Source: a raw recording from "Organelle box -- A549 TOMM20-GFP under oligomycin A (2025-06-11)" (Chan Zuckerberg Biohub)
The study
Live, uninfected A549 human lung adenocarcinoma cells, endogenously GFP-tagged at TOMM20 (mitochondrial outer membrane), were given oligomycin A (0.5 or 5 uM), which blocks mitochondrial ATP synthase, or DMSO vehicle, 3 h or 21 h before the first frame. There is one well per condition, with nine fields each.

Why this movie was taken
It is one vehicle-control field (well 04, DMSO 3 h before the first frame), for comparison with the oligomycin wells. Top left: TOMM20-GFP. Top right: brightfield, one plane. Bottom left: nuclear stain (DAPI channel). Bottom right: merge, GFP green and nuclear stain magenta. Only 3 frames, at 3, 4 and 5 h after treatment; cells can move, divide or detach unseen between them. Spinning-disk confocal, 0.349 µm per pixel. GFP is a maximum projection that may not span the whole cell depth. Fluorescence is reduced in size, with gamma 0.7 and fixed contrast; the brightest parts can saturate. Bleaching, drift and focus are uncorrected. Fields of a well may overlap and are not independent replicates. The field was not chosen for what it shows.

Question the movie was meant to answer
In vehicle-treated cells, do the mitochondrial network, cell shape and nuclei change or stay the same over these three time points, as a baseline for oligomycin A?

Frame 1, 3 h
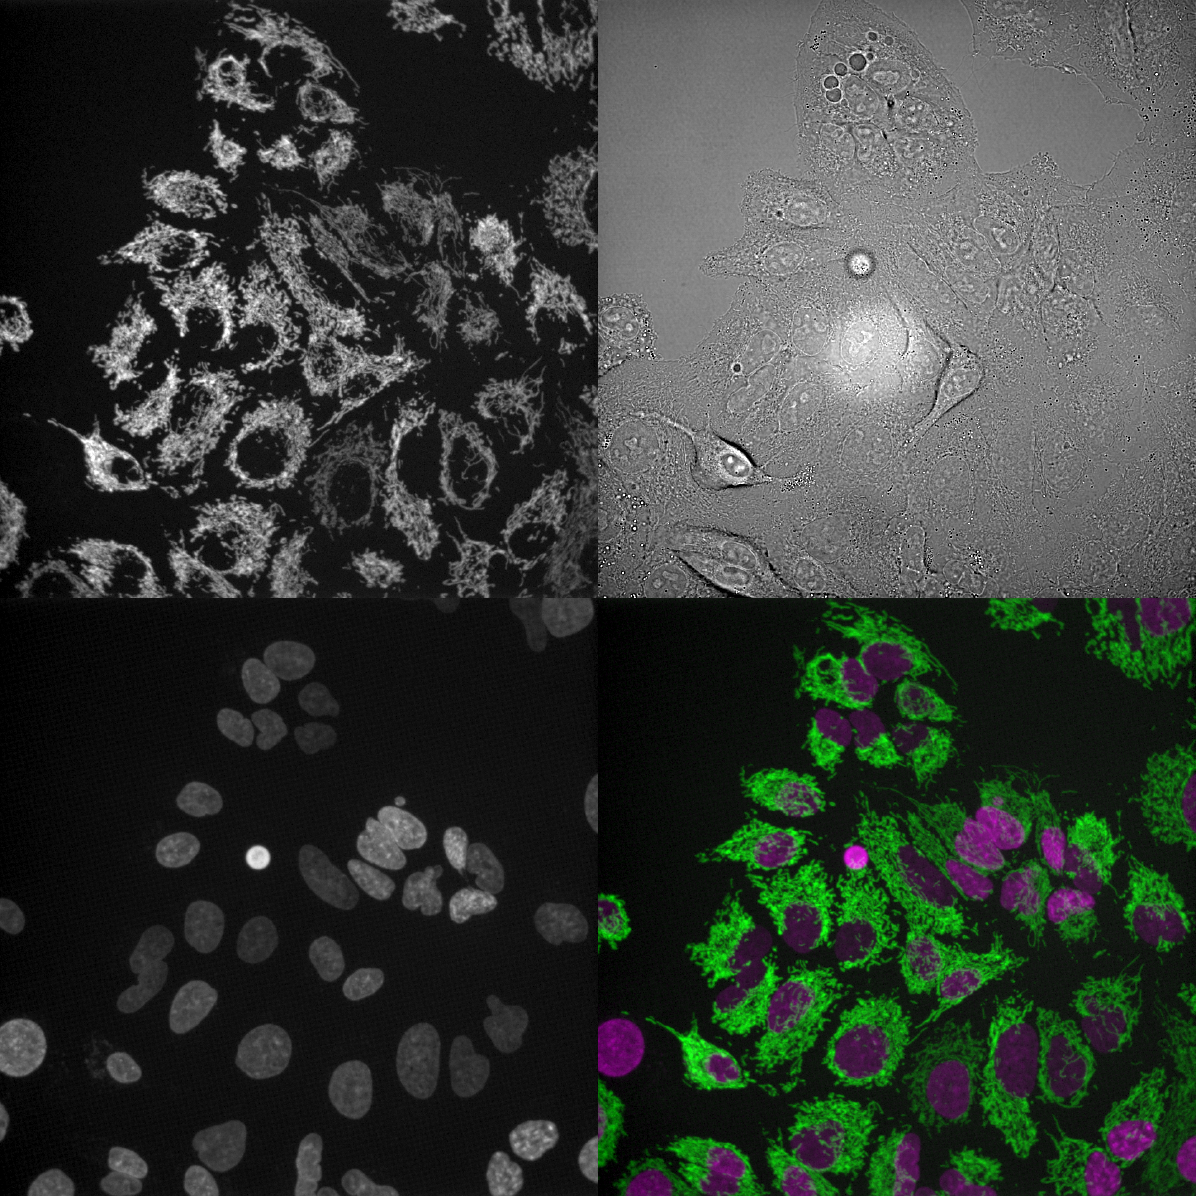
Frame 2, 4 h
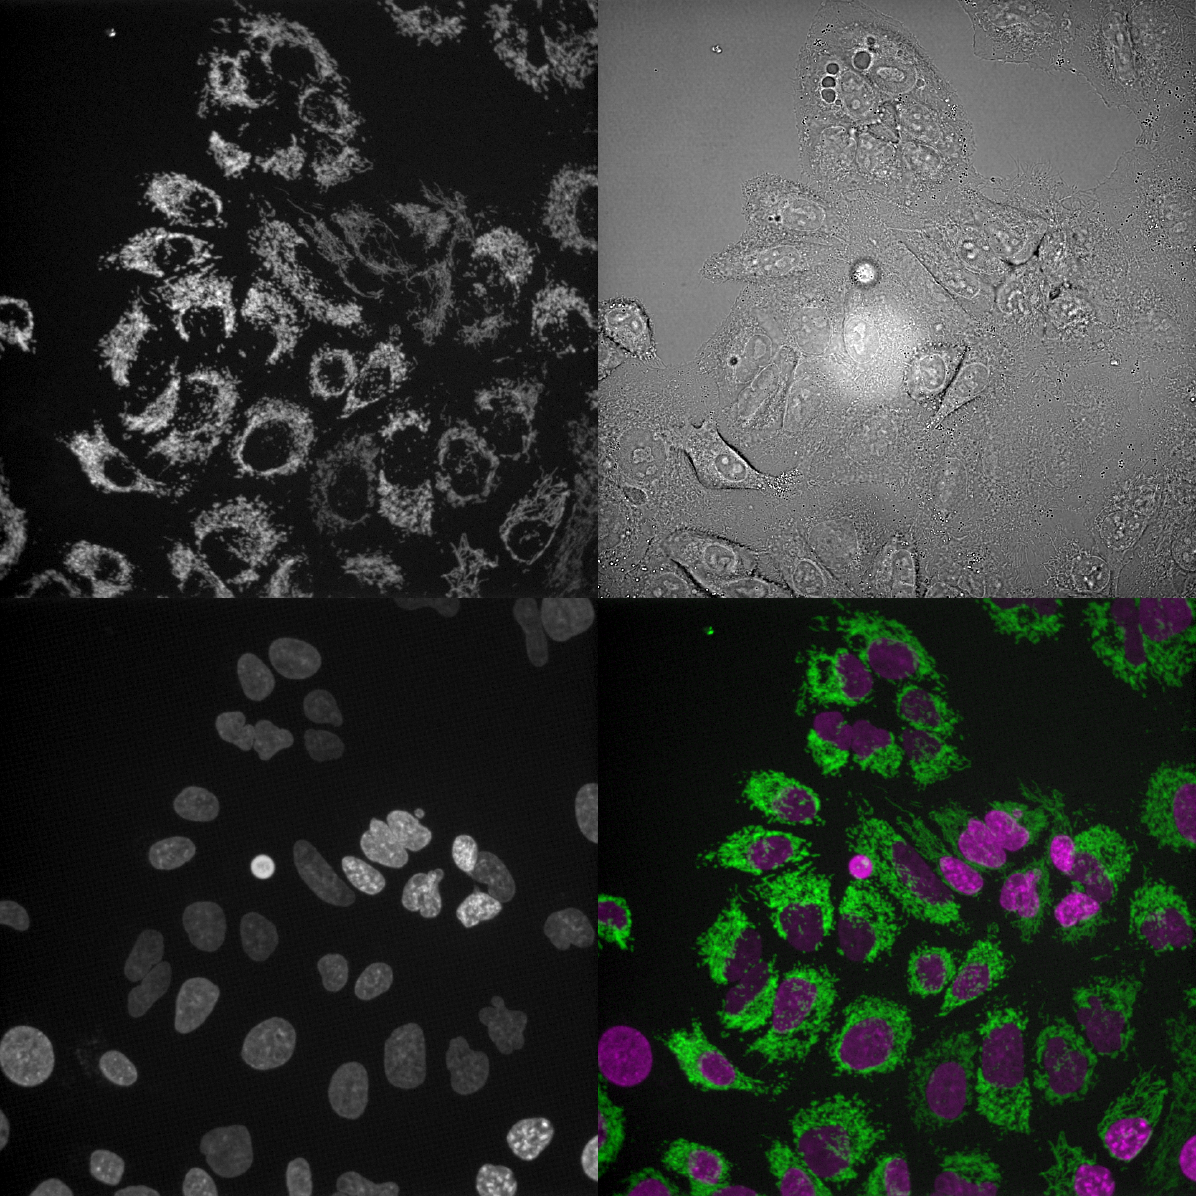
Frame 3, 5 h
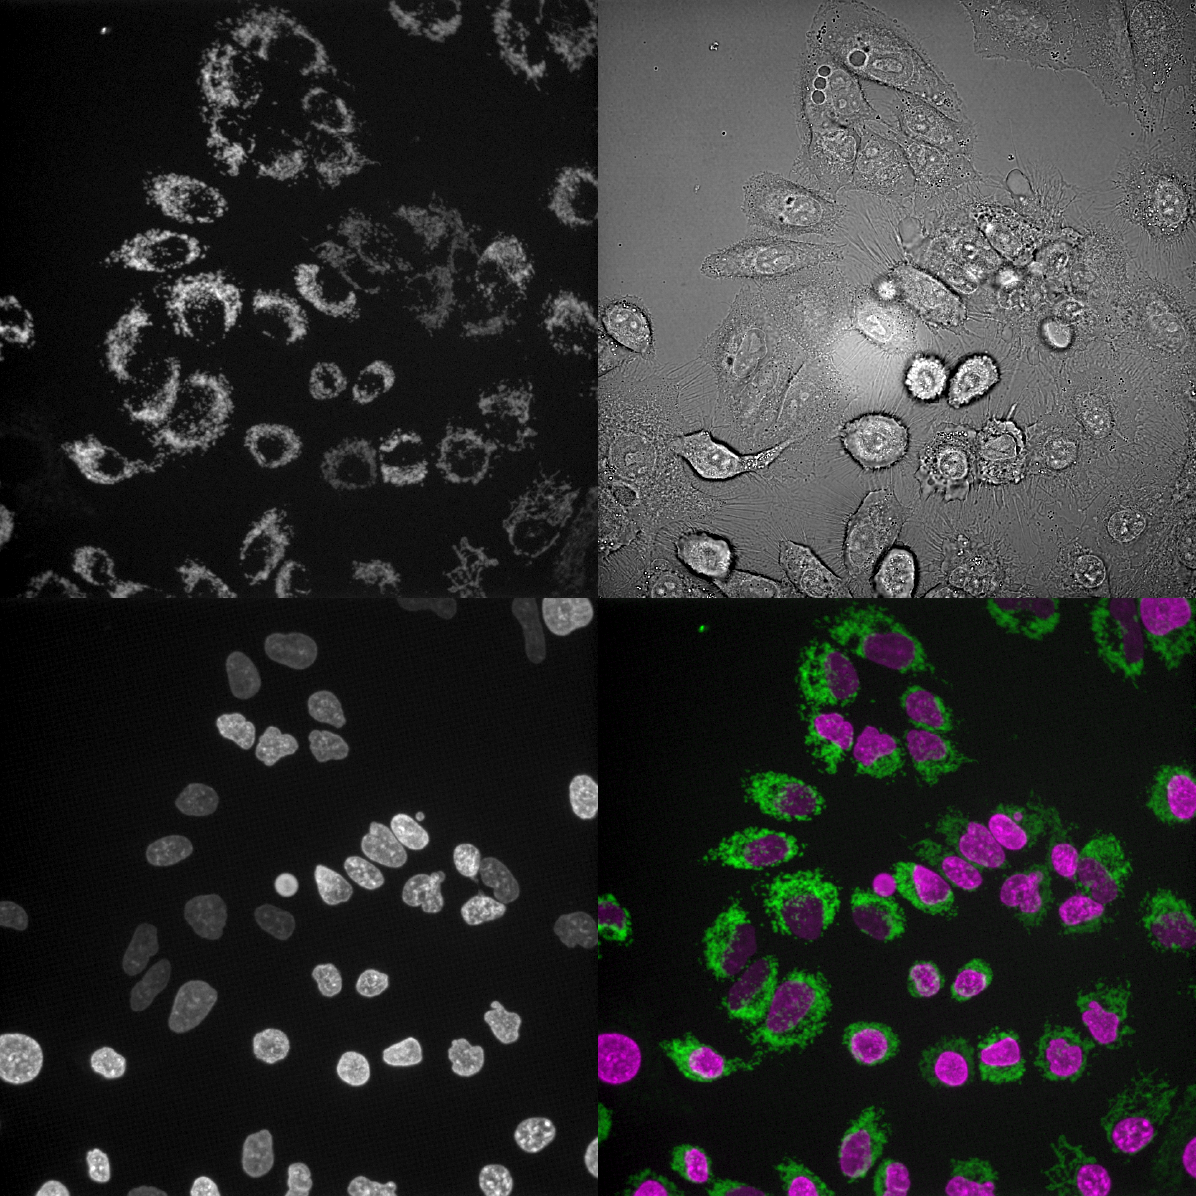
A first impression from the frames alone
One cell inside the bright-nucleus cluster keeps the opposite phenotype: brighter TOMM20 and a nucleus that stays dim to 5 h. Seen: among touching cells with dim TOMM20 and bright nuclei, one at the right of the cluster has clearly brighter TOMM20 and a dim nucleus at 3, 4 and 5 h, although its neighbours are strongly stained. Inference: cells in contact share almost the same light dose, medium and dye, so the difference is more likely carried by the cell (dye export, membrane permeability, clone identity) than by its position. It also extends the inverse link between TOMM20 level and dye to single-cell resolution.

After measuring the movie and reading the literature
A weakly stained nucleus among strongly stained neighbours
In one patch of lung cancer cells with strongly stained nuclei and faint mitochondrial label, one cell touching the patch's edge has brighter mitochondria and a nucleus about 2.4 to 3 times dimmer than all six patch nuclei at three time points, for reasons that this recording cannot show.

The tests that would settle the cause were not available: no efflux inhibitor, dye identity, lineage or raw stacks. The test of a general TOMM20-dye link came out weak. What follows is one cell, and mechanism is untested.

Seen: in this vehicle field six touching cells have faint TOMM20-GFP and strongly stained nuclei. One cell at their right margin has a nucleus dimmer than 6 of 6 and TOMM20 brighter than 6 of 6 at 3, 4 and 5 h, about 2.4-3 times dimmer than their mean. Its nucleus is as sharp as the field median. An overlapping field, with the patch on the other side of the image, gives the same result (13-14 matched nuclei, rho 0.98-1.00). Focus and position are therefore excluded for the nucleus. For TOMM20, a maximum projection could exaggerate the contrast.

The framing needs correcting. At 3 h 13 of 32 nuclei are dimmer than this one, so the patch is the exception. The nucleus also brightens, 1.38-fold against 1.33-2.05 in four trackable patch nuclei. A second bright-TOMM20, dim-nucleus cell lay at the left edge; by 5 h its nucleus was as bright as the patch with TOMM20 still high. High TOMM20 is thus not sufficient to keep a nucleus dim.

Is there a general inverse link? Pooled over four vehicle fields rho is about -0.2 and loses significance without this patch. Low-dye cells occur in 3 of 4 other fields, but the full pair with TOMM20 over 1.5 times neighbours is found away from this patch in only 1 of 6, 0 of 7 and 0 of 14. Against my reading, those cells lean to slightly brighter TOMM20 (5/6, 6/7, 9/14, base rate about half), the neighbour-corrected correlation reaches p=0.02 at 4 h with the patch included, and a second low-TOMM20 patch in the same well has brighter nuclei, 3 of 3 measured. Single low-TOMM20 cells fit poorly (5 of 8). I therefore lowered the ordinary-variation reading to 55% and left a real link at 20%.

Inferred: the difference belongs to the cell's dye handling; efflux, uptake, injury and DNA content are not separated. That the patch is a clone is also inference, from spatial clustering of TOMM20 alone.

The record has no paper. The nearest known work opened is PMC5113006, on A549 cells with an ABCG2-dependent, non-genetic low-Hoechst state; PMC8121950 links mitochondrial ATP to Hoechst export. New here is one in-place example. The next step is to score both patches blind in raw stacks of all fields, then stain with an efflux inhibitor.

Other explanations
- Real inverse link between TOMM20 or mitochondria and dye (about 20%). For: the target, the second low-TOMM20 patch (3 of 3 nuclei above median) and the slight lean listed above; PMC8121950 shows mitochondrial ATP powers Hoechst efflux in ABCG2-expressing cells. Against: pooled rho -0.19 to -0.20 over four DMSO fields (p 0.03-0.05, n~105) falls to -0.11 to -0.15 (p 0.14-0.33) without the cluster; of 8 other distinct low-TOMM20 cells at 3 h, 5 have dye above the field median, two of them at only 1.02-1.03; the left-edge cell turned bright with TOMM20 still high. TOMM20-GFP is not ATP output.
- Injury or light-driven dye entry in neighbours (about 12%). For: many cells round up and brighten by 5 h. Against: the cluster was already bright while spread at 3 h; fold change does not track nuclear shrinkage here (rho 0.22, p=0.25), though it tracks it in the same direction in DMSO 21 h (rho 0.62, p=0.002), where shrinkage would give the opposite sign.
- DNA content (about 10% as main cause). For: the 2-3x integrated difference approaches G1/G2. Against: integrated signal of trackable nuclei rises 1.3-2x within 2 h.
- Artefact of focus, position or segmentation (<2%).

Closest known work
- PMC5113006 (opened), nearest: same A549 line; ABCG2/FTC-dependent low-Hoechst side population of 2-20%, a continuum also shaped by DNA content; clones from sorted low- and high-ABCG2 cells regrew both states. Differs: cytometry of detached cells, no mitochondrial marker, no neighbours. Left as new: one in-place example of contrast between touching cells.
- PMC8121950 (opened): mitochondrial ATP fuels ABC efflux; oligomycin or rotenone restores Hoechst accumulation in 293T-ABCG2 cells. Differs: population level, not TOMM20 level.
- PMC5097359 (abstract only): low-Hoechst side population and metabolism in C6 glioma.
- PMC5758606 (abstract only): bright live-stained nuclei as a sign of cell damage.
- PMC7948979 (abstract only): regulated Hoechst 33258 uptake, an alternative to efflux.

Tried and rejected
- First segmentation split the target nucleus; redone. Two large cluster nuclei stay merged at 3 and 4 h in the second; their separate values come from a check, and the merged object's 0.59 fold is not used.
- Focus, stage position, saturation: rejected.
- General inverse relation: per field significant in main only at 5 h (rho -0.49, p=0.004) and in 002002 at 4 and 5 h (p~0.04-0.05), plus one integrated test there (p=0.02); not in 000001, DMSO 21 h or oligomycin 0.5 uM. These are many tests, uncorrected.
- Starting TOMM20 as predictor of brightening: not significant in main (rho -0.26, p=0.18), borderline in 000001 (-0.42, p=0.05).
- Projection and processing: GFP is a maximum projection, so cell thickness and mitochondria heaped over the nucleus could exaggerate the TOMM20 contrast, and this was not testable without raw stacks. The nuclear projection is not stated. 8-bit gamma video and downsizing cannot plausibly create a 2.4-3x difference between touching nuclei seen from two stage positions. No averaging over time or excerpting is involved: all 3 frames were used.
- My first draft said similar cells occur in 2 of 4 fields with unremarkable TOMM20; the recount gives 3 of 4 and a slight lean to brighter TOMM20.

